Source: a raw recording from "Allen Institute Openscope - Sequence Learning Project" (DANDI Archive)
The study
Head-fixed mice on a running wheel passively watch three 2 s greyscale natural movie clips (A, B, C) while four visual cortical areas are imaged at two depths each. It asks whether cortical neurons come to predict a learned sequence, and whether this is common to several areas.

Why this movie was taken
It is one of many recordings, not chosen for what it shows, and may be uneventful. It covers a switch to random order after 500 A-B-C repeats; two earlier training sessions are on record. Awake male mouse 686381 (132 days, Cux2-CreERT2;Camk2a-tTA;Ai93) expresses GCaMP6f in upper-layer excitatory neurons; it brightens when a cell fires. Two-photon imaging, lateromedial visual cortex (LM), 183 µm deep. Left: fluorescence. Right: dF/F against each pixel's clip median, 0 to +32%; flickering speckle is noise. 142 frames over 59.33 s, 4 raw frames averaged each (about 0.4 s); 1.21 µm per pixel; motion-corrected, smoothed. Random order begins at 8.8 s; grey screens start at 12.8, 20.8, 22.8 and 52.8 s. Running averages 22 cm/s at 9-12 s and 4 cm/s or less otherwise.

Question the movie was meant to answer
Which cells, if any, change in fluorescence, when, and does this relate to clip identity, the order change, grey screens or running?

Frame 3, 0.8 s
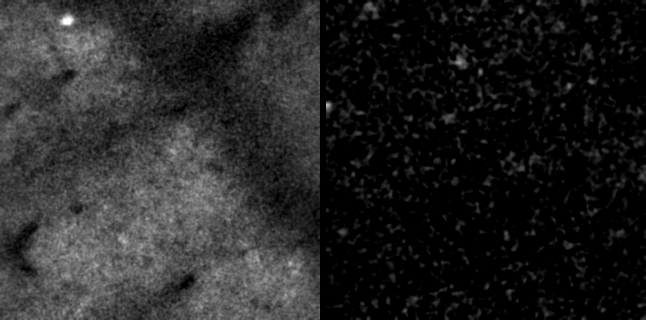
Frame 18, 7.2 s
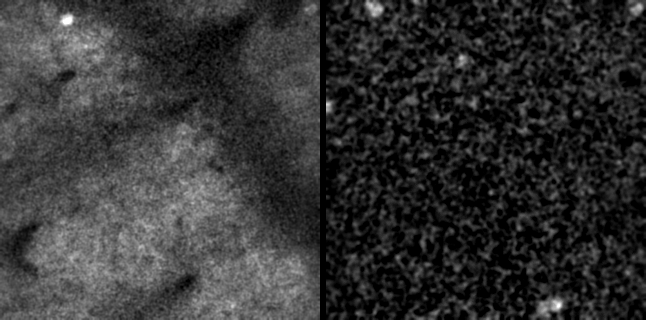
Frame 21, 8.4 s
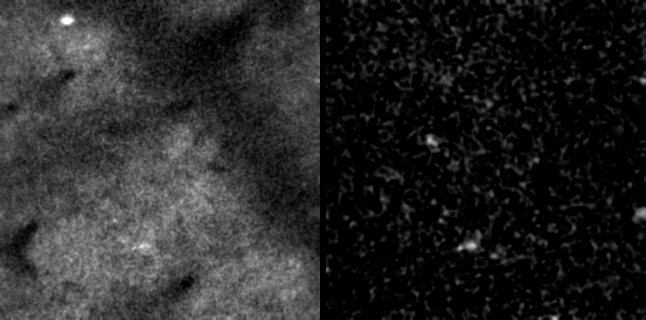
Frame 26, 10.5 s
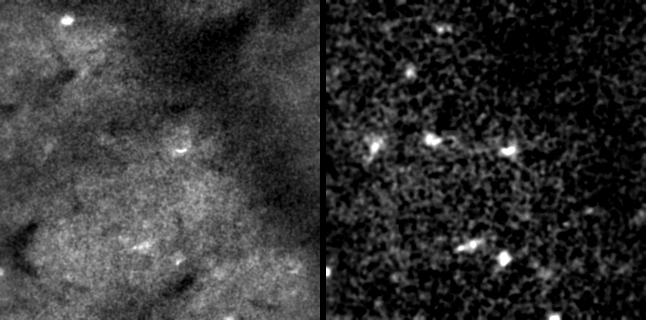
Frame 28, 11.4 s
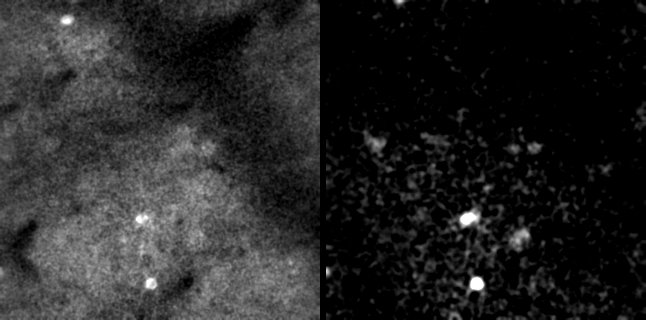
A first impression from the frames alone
C-onset cell is graded by what came before: strongest after grey, intermediate after A, weak after B in the practised order, not reported when C repeats C. Seen: at a matched phase (0.3-0.4 s into C) the cell is saturated in the two C clips after grey (15.1, 25.2 s), clear in the two after A (49.2, 57.2 s) and faint after B in practised order (7.2 s). My notes do not report it in either C-after-C repeat (8.8, 50.8 s), although C's lower-right and lower-border cells still fired there. The summary noted only the grey effect. Inference: this ranking fits stimulus-specific adaptation, but it also fits suppression of an expected C (B predicts C) or a response to the size of the image change. It is one of the few signals here whose amplitude could carry sequence history. Cases per condition are very few, and two other B-to-C passes fall somewhere in the 10-35% range.

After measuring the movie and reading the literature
One cell answers clip C most after grey
In one cell of one mouse's visual cortex, which lit up at all 10 starts of movie clip C, the 2 responses after a grey screen were the largest, about 2.3 times the other 8, but it also fired both times that C followed itself and the claimed ranking by the preceding clip rests on two trials each.

The decisive test, many random-order trials per predecessor with eye tracking, cannot be run here: this clip holds ten C onsets, two each after grey, A and C and four after B, and one cell.

That cell, an upper-layer excitatory neuron in lateromedial visual cortex beside a vessel shadow, responds at 10 of 10 C onsets and at no A, B or grey onset. The transient lasts one or two frames and begins roughly 0.15-0.35 s into the clip, depending on how frames are time-stamped.

Part of the proposed grading stands. Both C clips after grey (41.7, 54.7%) exceed all eight others (8.9-28.9%), at every ROI size and with the ROI placed from non-grey events only. Four-frame averaging of identical responses would give a grey/rest peak ratio of 0.83-1.12, far from the observed 2.3. Display clipping could only shrink the effect.

One part is wrong: the cell fires at both C-after-C onsets, about as strongly as after B (0.97x). That speaks against stimulus-specific adaptation, although one of them is among the two weakest responses.

The middle ranks are uncertain. Both A events top all six B and C events by peak and fitted amplitude, but not by integral, and group tests without grey give p=0.05 to 0.25. The A events are also confounded: one follows 14 s without C, the other comes soon after grey. B and C interleave once timing is corrected. Both trained B>C peaks are below both random ones, but after timing correction only one of the two is weak.

A same-field movie nine days earlier shows how much chance could do. A signal at the expected place locks to C (6 of 10 onsets, none to A or B), yet although every C follows B its size runs from none to twice the mean. Against that spread the grey effect is moderately unusual (p=0.03, if it is the same cell). Nor does it generalise: six other C-preferring ROIs average 0.95x after grey, and the two testable other movies show no consistent boost.

What is seen is a selective cell with two large responses after grey; the cause is untested. I infer ordinary movie-evoked gain variability, as in PMC8397750, plus a probable recovery from pattern-general adaptation during grey; PMC5298877 warns that adaptation can be absent in awake mice. The record reports no such result and no paper was found.

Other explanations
(1) Chance ordering from trial variability. For: within one condition (B>C) the probable same cell ranged from none to 2.05x its mean, CV 0.69, about 14% of it measurement noise; chance that a grey pair ranks top two in at least 1 of 7 C cells is 15%, and that some pair of grey, A or C is top or bottom two in at least 1 of 7 is 63%. Against: size of the grey gap; within-B>C CV in this movie is 0.38. 35% for grey, 65% for A vs B/C.
(2) Stimulus-specific adaptation: predicts C>C weakest. Against: fires at 2 of 2 C>C, 0.97x B>C; six other ROIs average 1.19x after C. For: 50.8 s is among the two weakest (8.9%), and C>C has the lowest mean peak. 8%.
(3) Suppression of an expected C: predicts trained B>C < random B>C. For: by peak both trained (19.1, 9.8) lie below both random (21.9, 21.0), n=2 vs 2. Against: by fit 84 and 30 vs 71 and 81, so it rests on one trial; C>C, an unexpected C, is not larger. 8%.
(4) Size of image change: clip pixels not available; cannot be tested. Response starts about 0.15-0.35 s in, depending on time stamping (fit 0.35 s). 10%.
(5) Time since last C, or a recent grey: one A>C event (48.8 s) follows a 14 s gap and the other (56.8 s) comes one clip after grey, so A is confounded. Rho with peak 0.74 (p=0.013), with integral 0.44 (p=0.20); 6.8 s had a 4 s gap and was weak. 12%.
(6) Running, arousal or eye position: running at 9-12 s precedes one grey event; the larger grey response had about 1 cm/s. Eyes unknown. 7%.
(7) Motion, focus, display or averaging artefact for the grey effect: under 2%. Rivals can overlap.

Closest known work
NEAREST OPENED: PMC8397750 (passages): mouse V1 layer 2/3 cells give brief, time-locked episodes to a natural movie, with amplitude varying across trials and more across weeks. Same: brief fixed-phase response with variable gain. Different: V1, one 30 s movie always after 5 s grey, preceding clip not varied. Left as new: only that, in one LM cell, the 2 C onsets after grey were larger than the 8 after clips.
PMC3789212 (opened by passages): V1 contrast adaptation depends on pattern match; grey as unadapted reference. Gratings, electrophysiology.
PMC5298877 (opened by passages): in awake mice adaptation during sustained gratings was absent or reversed. Speaks against assuming adaptation here.
PMC9981605 (opened by passages): V1 responses modelled as adaptation plus expectation. Gratings, many trials.
PMC10849505 (opened by passages): learned grating sequences in V1 with 800 ms grey between; passages read show no ranking by predecessor.
PMC8295255 (opened by passages): rat cortex, movies, adaptation shapes response dynamics.
Seen in search abstracts only, not opened: PMC10724159, PMC12803279, PMC13648692.

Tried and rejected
Rejected: absence in C>C (2 of 2 present). Motion (shifts 0.2 px or less), repeated frames, focus, ROI size, neuropil and ROI centring on grey events do not explain the grey effect.
Projection, averaging, excerpting: single plane, no projection. Four-frame averaging of an identical transient would give a grey/rest peak ratio of 0.83-1.12 (integral 0.95-1.01), so it cannot make the observed 2.3x, but it can reorder A, B and C peaks. The dF/F panel clips at 32% and some left-panel ROI pixels reach 255, which only shrinks grey peaks. The 59 s excerpt is what limits the counts: it could have produced the ranking by chance sampling.
Tried: population check for grey boost or C>C suppression, neither found; another strong C cell (x=230, y=304) is weakest after A (0.38x) and full-sized after C; time since last C, inconsistent.
Positive controls: the detector finds the target without being pointed to it; in the P123 movie the C lock is exceeded only by shifts near whole sequence periods (top eight shifts).
Limits: 0.42 s frames; P123 match is positional, 16 µm shallower and partly elongated, so identity is probable, not proven; two of the seven C ROIs lie 13 px apart and may share signal; no pupil data or clip frames.

